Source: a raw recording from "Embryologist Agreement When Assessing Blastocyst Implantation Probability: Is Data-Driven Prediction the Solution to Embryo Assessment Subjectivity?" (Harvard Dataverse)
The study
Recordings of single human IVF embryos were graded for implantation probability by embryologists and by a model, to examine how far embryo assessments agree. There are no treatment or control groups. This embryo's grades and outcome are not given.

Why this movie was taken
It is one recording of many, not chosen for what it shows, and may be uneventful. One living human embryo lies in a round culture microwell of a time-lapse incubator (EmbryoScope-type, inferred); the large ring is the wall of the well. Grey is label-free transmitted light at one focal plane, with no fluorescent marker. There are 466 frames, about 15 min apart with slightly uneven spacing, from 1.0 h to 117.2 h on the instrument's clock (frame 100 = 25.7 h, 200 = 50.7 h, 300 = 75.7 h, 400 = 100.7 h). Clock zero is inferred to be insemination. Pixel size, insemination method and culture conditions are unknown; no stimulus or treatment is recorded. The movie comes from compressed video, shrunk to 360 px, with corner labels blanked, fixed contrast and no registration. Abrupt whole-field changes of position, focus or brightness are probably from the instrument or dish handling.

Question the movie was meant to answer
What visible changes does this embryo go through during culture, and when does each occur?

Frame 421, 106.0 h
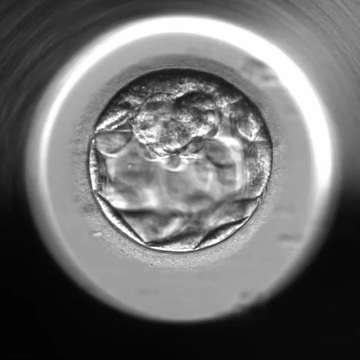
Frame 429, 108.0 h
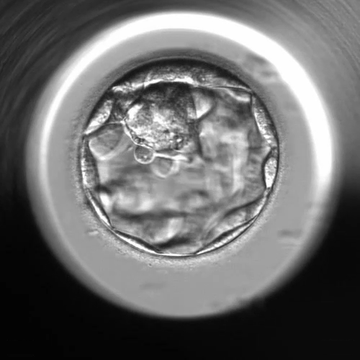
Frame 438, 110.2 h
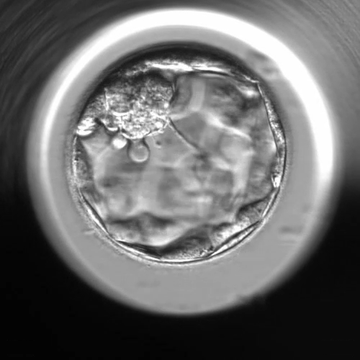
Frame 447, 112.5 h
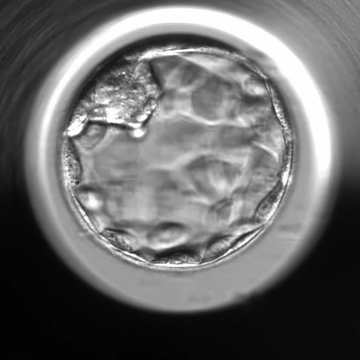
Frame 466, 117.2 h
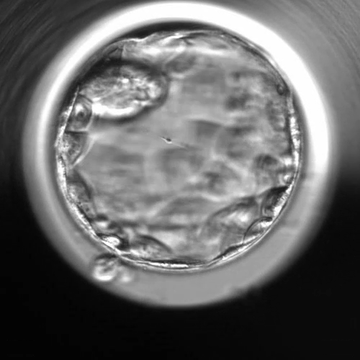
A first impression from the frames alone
Body grows outside the zona and gains granular content and a second lobe, with no visible neck. Frames: a speck at 113.7 h becomes a clear sphere by about 116.2 h, granular from 116.5 h and two-lobed by 117.2 h. Inference: clear cytoplasm or a bleb may pass a very narrow hole first, with organelles following, which would be an early step of hatching. The order clear, then granular, then lobed could reveal how a trophectoderm cell is squeezed through a small pore such as an injection track. ICSI itself is only inferred.

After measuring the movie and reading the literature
Embryo seems to start hatching through tiny gap
In its last four hours of filming, a human embryo grew a small bubble outside its shell that looked clear and then grainy; one of three other embryos did much the same, which fits the start of hatching through a very small opening, though no opening was seen clearly in this embryo.

What could not be tested comes first. There is one focal plane, no label, no recorded insemination method, and the movie stops at frame 466. Focus of the body itself was not measured. Passage through a pore is therefore inferred.

A human blastocyst hatches by passing trophectoderm through a gap in the zona (established knowledge), and this embryo seems to reach the start of that step. The body itself is real. Nothing lies outside the lower-left zona through frame 451; a speck or cluster of bright spots appears at 452-456, a clear sphere by 457-458, granular content at 463 and a second lobe at 465-466. Area outside the fitted zona edge rises from 0-17 to 635 px2, with dips at 455 and 465, while the adjacent arc stays nearly empty. Texture is 5.0-7.2 in frames 459-462 and 14.0-21.0 in 463-466; earlier values of 13.5 and 9.8 at 457-458 probably include the rim. The trophectoderm band does not sharpen over the step, though the left zona rises slightly. No neck is resolved, apart from a suggestive notch at 466.

One of three other embryos repeats it. QCFV_894 grows a sphere from frame 459; texture at the crossing rises from about 10 to 14.8 and then 19-27, and a dark line crosses the zona from 462. Its outer spheres are mostly but not all clearer (5.5-16.0), and overlap may add texture. DYYX_1031 and TGNE_195, by eye less expanded, show no body in the sampled frames.

Extrusion from the embryo is likely (about 85%), and drifting debris is not. A true clear-then-granular passage is an even call (about 50%): degeneration of a detached bleb, focus, overlap or compression could each produce the same look. Single-plane capture, 15-min sampling, video compression and shrinking to 360 px could hide faint early granules or a neck, but would not create a body that grows for 15 frames at one site. The injection-track idea is unsupported: no earlier mark is seen at that arc.

The record does not mention the event; the paper was not found in the open collection. The nearest opened paper, PMC5911372, already shows in mouse a small mass of cells starting to emerge by a roughly 5 um breach, and cytoplasm leaving through a breach under hypotonic shock. PMC5383253 and PMC5760060 cover hatching through small openings. Only the order, in two human embryos, remains new. Focal stacks running past this point, with membrane and nuclear labels in donated embryos, would decide it.

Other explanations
1. Free debris or detached cell settling by the zona, about 5%. For: no resolved neck; motes drift in this well. Against: it appears and grows in place over 15 frames and gains content; QCFV_894 does likewise with a line across its zona.
2. A bleb or expelled fragment that has lost continuity and is degenerating, about 10% for the body. For: smooth spheres look like blebs, and granularity could be degeneration rather than inflow. Against: area still rises net over 463-466 and lobes are added; QCFV_894 granules sit mainly at the crossing.
3. Focus change, overlap of bodies, or video compression making a body look clear and later granular; with rival 2, this holds the other 50% for the ORDER, and does not explain the body. For: single plane, defocused-looking 453-456, slight rise in zona texture, overlap in QCFV_894. Against: trophectoderm band does not sharpen; the rim looks crisp at 459-462 by eye.
4. Origin of the gap: injection track, sperm-penetration slit, or local thinning or lysis. Cannot be separated here.

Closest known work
Nearest: PMC5911372 (opened), mouse: embryos with a roughly 5 um zona breach started hatching with a small mass of zona-breaker cells, a roughly 1 um breach changed nothing, and hypotonic treatment drove cytoplasm out through the breach. Same: a small mass or cytoplasm leaving by a narrow gap. Differs: mouse, artificial breach or shock. Left as new: only the clear-then-granular order, in two human embryos.
PMC5383253 (opened): mouse figure-8 hatching through small openings; cites ICSI and assisted-hatching holes as a cause. Differs: blastocyst portions through openings up to 25 um, not the first bleb.
PMC5760060 (opened): human 8-shaped blastocysts; trophectoderm herniates through made holes. Differs: large holes, no first step.
PMC12985992 (opened): spontaneous human hatching goes with zona thinning; no extrusion detail in passages read.
PMC8356461 (opened): human blastocysts expel cells and debris, left in the zona after hatching; bears on rival 2.
PMC10366360 and PMC7022257 (opened): nothing on this in the passages read.

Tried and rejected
Circle fit of the body: locked on the crescent, not used. Earlier mark in the zona at that arc, frames 1-420: only the separate speck at (98,243). Injection mark in frames 1-40: none identified. Whole-well step or duplicated frames: none that explain the body. Plain box s.d.: contaminated by the zona, replaced by a check. Not done: rim sharpness of the body per frame (call budget nearly spent); other focal planes and uncompressed data (do not exist here).

